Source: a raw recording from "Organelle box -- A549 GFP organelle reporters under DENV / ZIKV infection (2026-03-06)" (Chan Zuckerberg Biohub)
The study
Live A549 human lung adenocarcinoma cells, each well carrying one GFP-tagged organelle marker, were imaged in 3D every 6 hours on a spinning-disk confocal, uninfected or after adding Dengue or Zika virus. With this marker there are 8 Zika fields (well D6), 9 Dengue fields (C6) and 17 uninfected fields (A6, B6).

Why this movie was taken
It is one field of the Zika well in a survey of organelles under infection; it was not chosen for what it shows. Left panel: GFP-tagged PEX3, a peroxisome marker, as a maximum projection that may not span the whole cell depth. Right panel: label-free phase of the same field, one plane, reconstructed from brightfield. No channel reports which cells are infected. There are 4 frames, at 0, 6, 12 and 18 h after the first; filming began a few hours after virus was added, exact delay and dose not given. Scale 0.353 µm per pixel. Fluorescence is reduced in size, with fixed contrast and gamma 0.7; the brightest parts can saturate. Bleaching, drift and focus are uncorrected. Cells can move, divide or detach unseen between frames. Fields of one well may overlap and are not independent replicates.

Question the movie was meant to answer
Do the amount, brightness or distribution of the peroxisome marker, or the cells' number and appearance in phase, change over 18 h in a Zika-exposed well, and do any changes differ from those in uninfected wells?

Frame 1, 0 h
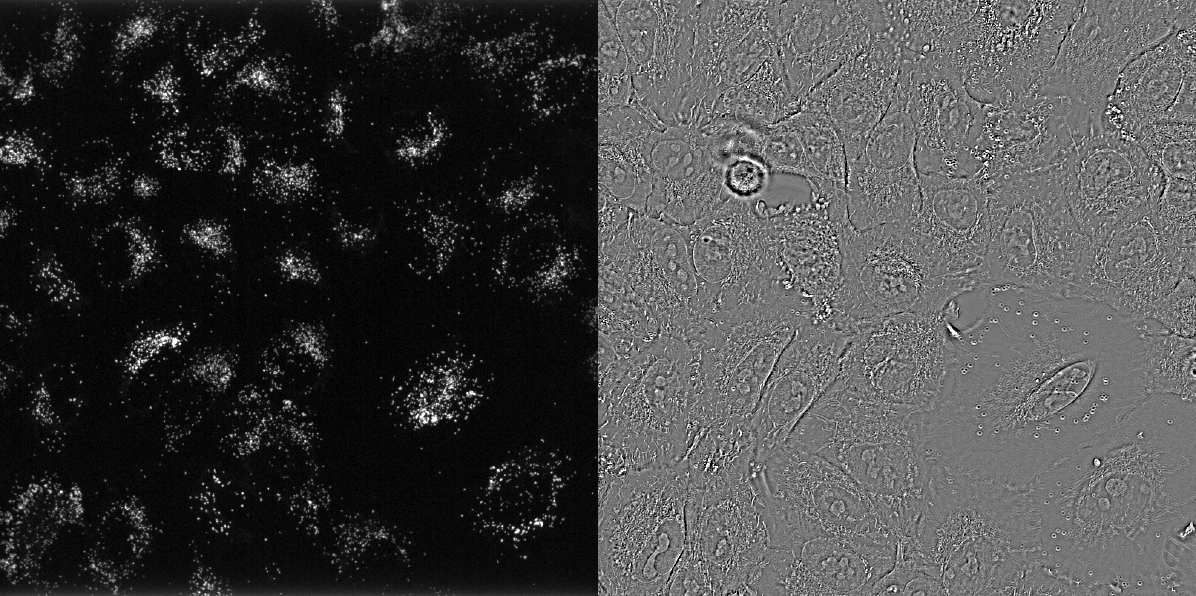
These A549 lung epithelial cells carry their peroxisomes as many separate organelles, which oxidise very-long-chain fatty acids, make ether-lipid precursors and handle hydrogen peroxide. PEX3 sits in the peroxisomal membrane and docks PEX19, the chaperone that delivers new membrane proteins, so the GFP-tagged protein marks the organelles themselves. Peroxisomes also carry MAVS, which relays viral RNA sensing to antiviral genes. In other work, flavivirus capsids bound PEX19 and Zika-infected astrocytes lost most of their peroxisomes by 48 h (PMC6678468), although capsid-driven loss in A549 cells did not need PEX19 binding (PMC8874546). Whether loss occurs here is the question.

At this first time point, already hours after virus was added, the population looks largely healthy. Cells form a nearly continuous sheet with intact nuclei and clear nucleoli. In most of them PEX3 marks discrete puncta, about 50 resolvable per perinuclear patch and certainly more where they overlap. There are exceptions: a thick, granular cell at the upper border has haze among its puncta, and two adjoining cells at the sheet's right edge show only faint PEX3 haze, perhaps from low tag expression, poor targeting or few peroxisomes.

Peroxisomes gather around nuclei, often as one-sided crescents, probably held there along microtubules. Their density and brightness vary between cells, with a very flat, spread cell in the sparser region among the brightest; uneven tag expression or cell thickness could explain this as well as infection. One rounded, refractile cell lies over a compact PEX3 cluster; it could be dividing or dying. Nothing yet identifies infected cells, so this frame is a reference point, not an uninfected baseline.

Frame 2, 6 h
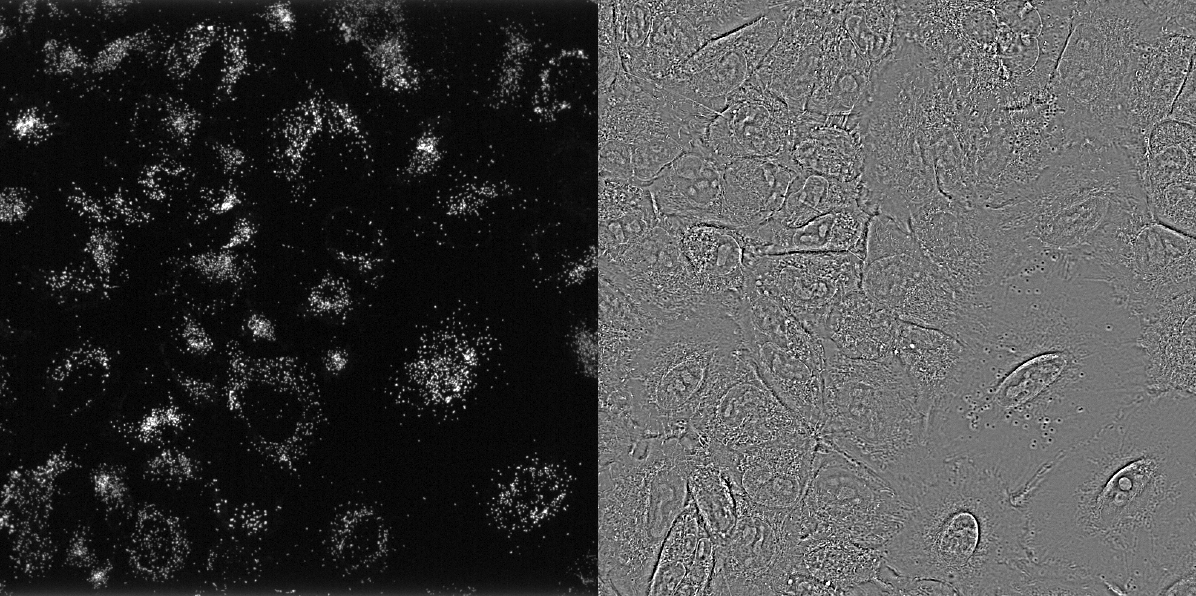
The cells keep their peroxisomes through this interval while the sheet reorganises around them. PEX3 still marks discrete puncta in most cells, and both the number resolved across the field and the number per perinuclear patch are almost unchanged, so neither membrane import nor organelle number shows an obvious failure. The large flat cell in the sparse region, one of the few that can be followed confidently, spreads its peroxisomes more widely: their typical distance from the centre of the population grows from about 12 to 14 µm. More puncta can be told apart in it, over 200 against about 140, probably because they overlap less rather than because new ones formed. Its lower neighbour moves the other way, with peroxisomes closing in from about 14 to 11 µm, so positioning is set cell by cell.

Most other cells have moved too far to match one-to-one, as expected of motile A549 cells over six hours. The rounded cell is gone from its place, and small, compact cells with tight PEX3 clusters now lie nearby, two of them close together. They could be daughters that inherited a share of its peroxisomes, but detachment or migration was equally unobserved. Beside the flat cell, others lie thinly spread with sharply outlined nuclei, probably because they have room to flatten, though infection stress could contribute. At the sheet's right edge, two neighbouring cells, probably the pair seen before, still show only faint haze. There is no widespread rounding or loss of cells, so neither cell death nor sheet-wide peroxisome depletion is evident yet.

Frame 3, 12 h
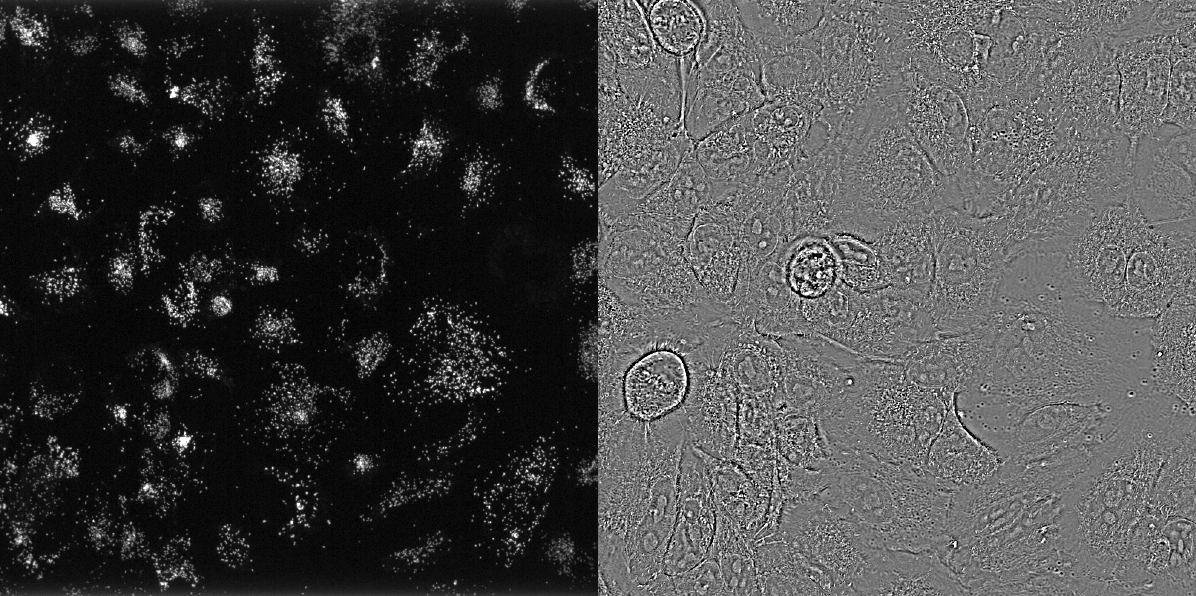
The cells still maintain abundant peroxisomes, while three have now rounded up, one near the top of the field, one mid-sheet and one at the left. The left and top ones keep thin strands to the substrate, as cells do when they round for division. PEX3 is sparse in the left one and confined to one half of the cell, and dim in the top one; both probably rise above the projected depth, so this is not evidence of loss. The mid-sheet one is coarsely granular inside, which fits dying as well as mitosis, and a compact ball of PEX3 puncta lies just beside it, probably in a neighbour.

In the sparse region, more cells now occupy the gap. The large flat cell, probably the one followed earlier, covers its cytoplasm more evenly with peroxisomes but over the same radius as before, about 14 µm. Its lower neighbour is the one that disperses, from about 11 to 15 µm. Flattening would draw the organelles outward, though altered microtubule transport could too.

Toward the right of the sheet, two granular cells with abutting nuclei, probably the faint pair now moved in from the edge, have only weak perinuclear haze and almost no puncta. Their nuclei and nucleoli look intact, and their haze is no weaker than before, so this looks like a standing difference between cells rather than new loss.

Elsewhere PEX3 remains punctate, with tight bright clusters in a few cells as before. Without an infection marker, neither the rounding nor the spreading can be assigned to Zika.

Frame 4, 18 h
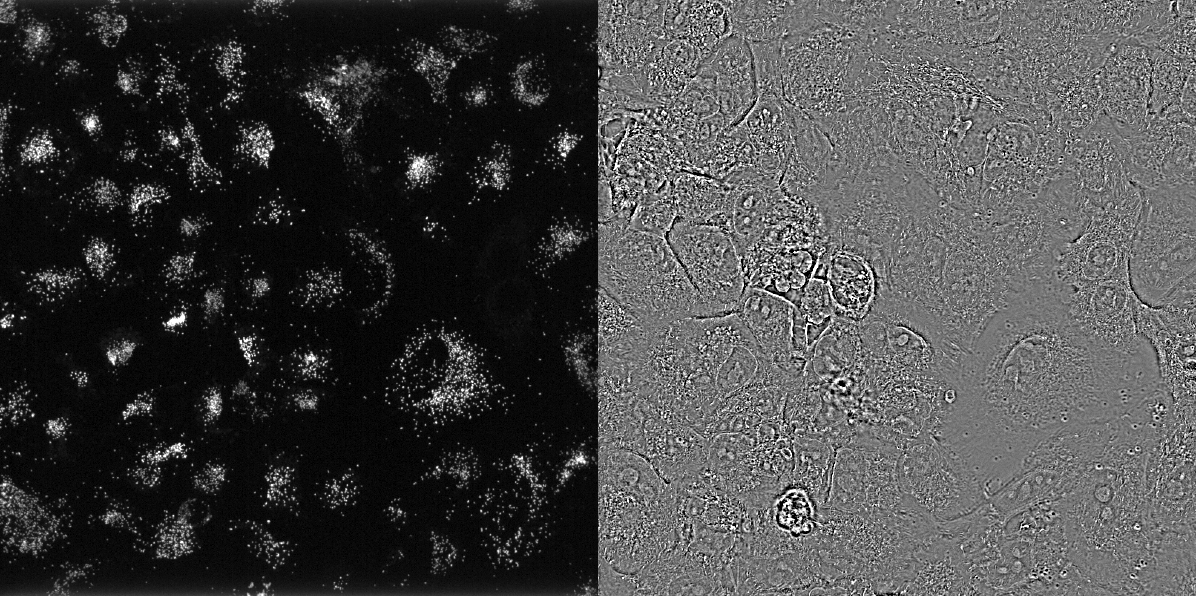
The cells end the movie with their peroxisomes still plentiful, punctate and mostly perinuclear, so this field shows no large sheet-wide loss. That does not rule out the loss reported in other work, where Zika-infected astrocytes were depleted at 48 h (PMC6678468), probably later than this frame.

The large flat cell has rearranged its peroxisomes without pulling them in: they keep the same spread, about 14 µm, but now close into a ring around a clear nuclear zone, denser on one side. More than 200 puncta are still resolved in it and its total PEX3 signal is higher than at 12 h, so it has kept its population. Microtubule-based positioning probably sets the pattern.

The main change is in the sheet itself, where raised, coarsely textured cells have become much more common. Mid-sheet, cells crowd into a raised cluster holding a rounded, outlined cell, a neighbour with large bleb-like lobes and, just below, a clump of coarse granules; a second raised, coarse patch lies at the upper left edge. Lower down, a small, lobed, refractile cell about 14 µm across, with little more than hazy PEX3, looks apoptotic. Crowding, extrusion from a dense sheet and virus-induced death could all contribute. The top and left rounded cells are gone, with flat, nucleated cells where the left one stood, consistent with completed division, though unseen.

The thick upper cell still has hazy PEX3 among its puncta, perhaps partly mistargeted tag or out-of-focus peroxisomes, and the faint pair toward the right, now one cell above the other, still has almost no puncta. With infection unmarked, none of these changes can be assigned to Zika from this field alone.

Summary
A549 cells keep peroxisomes as many separate organelles. PEX3 in their membranes receives PEX19, which delivers new membrane proteins; microtubules probably position the organelles, usually near the nucleus. At 0 h, already after virus addition, most cells form a nearly continuous sheet with PEX3 puncta in perinuclear patches and crescents. By 6 h the sheet has rearranged, the rounded cell has left its place, and a large flat cell has spread its peroxisomes from about 12 to 14 µm around their centre. It keeps that spread at 12 h and at 18 h, when they close into an asymmetric ring around the nucleus. At 12 h three cells are rounded. At 18 h flat cells occupy the left one's site, consistent with division, while raised, coarse cells, some blebbed, cluster mid-sheet and at the upper left edge, and one lobed cell lower down looks apoptotic. PEX3 patches, a rough proxy for cells, rise from 53 to 61, so growth probably continues.

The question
The amount of marker does not fall. Resolved puncta stay near 2,800–2,950 throughout, and signal per patch rises about 17%, within the 14–25% rise in three uninfected fields examined alongside. Erasing 30% of the puncta in a test lowered the count by a fifth, so a loss of that size across the sheet should have shown. Puncta resolved per patch slip from 53 to 47 here and also fall in two other Zika fields, but rise in the uninfected ones. Tighter packing in a denser sheet could merge puncta, so a small loss is neither shown nor excluded.

Phase differs more. Coarse, raised or refractile areas grow from 0.6% to 7% of this field and also increase in the two other Zika fields, but decrease in the three uninfected ones. This fits early cell damage under infection. However, the Zika fields are one well, began about twice as dense, and may differ in focus; one uninfected field grew much denser without this change, but stayed sparser than the Zika fields. Infection is unmarked, there is no pre-virus frame, rounded cells may leave the projected depth, and peroxisome loss in other Zika work was measured at 48 h (PMC6678468), probably after this movie ends. Losses confined to infected cells could therefore be missed.

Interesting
1. Two adjoining cells show faint PEX3 haze and almost no puncta. They are probably the same pair in all four frames, entering from the right edge, with no clear fading, so the state predates the movie. Low tag expression or poor targeting is likelier than loss during filming. None were obvious in the uninfected fields examined, but another Zika field has two bright, diffuse cells from 0 h, so tag heterogeneity is real. Staining for PMP70, catalase and Zika envelope protein would separate these.

2. The large flat cell's nucleus looks narrow and sharply outlined at 0–6 h, but broad at 18 h, bordered by an arc in phase. Flaviviruses concentrate ER into perinuclear replication compartments in other work (PMC10754076), but spreading or mistaken identity is plausible. Imaging every 10 minutes, then staining dsRNA, ER and microtubules, would test this.

3. Some compact cells gather PEX3 into very bright clusters. These may be centrosomal gathering, recent division or cell height; confidence in the cause is low. Full-depth imaging with centrosome and cell-cycle markers, in infected and density-matched uninfected wells, would distinguish them.

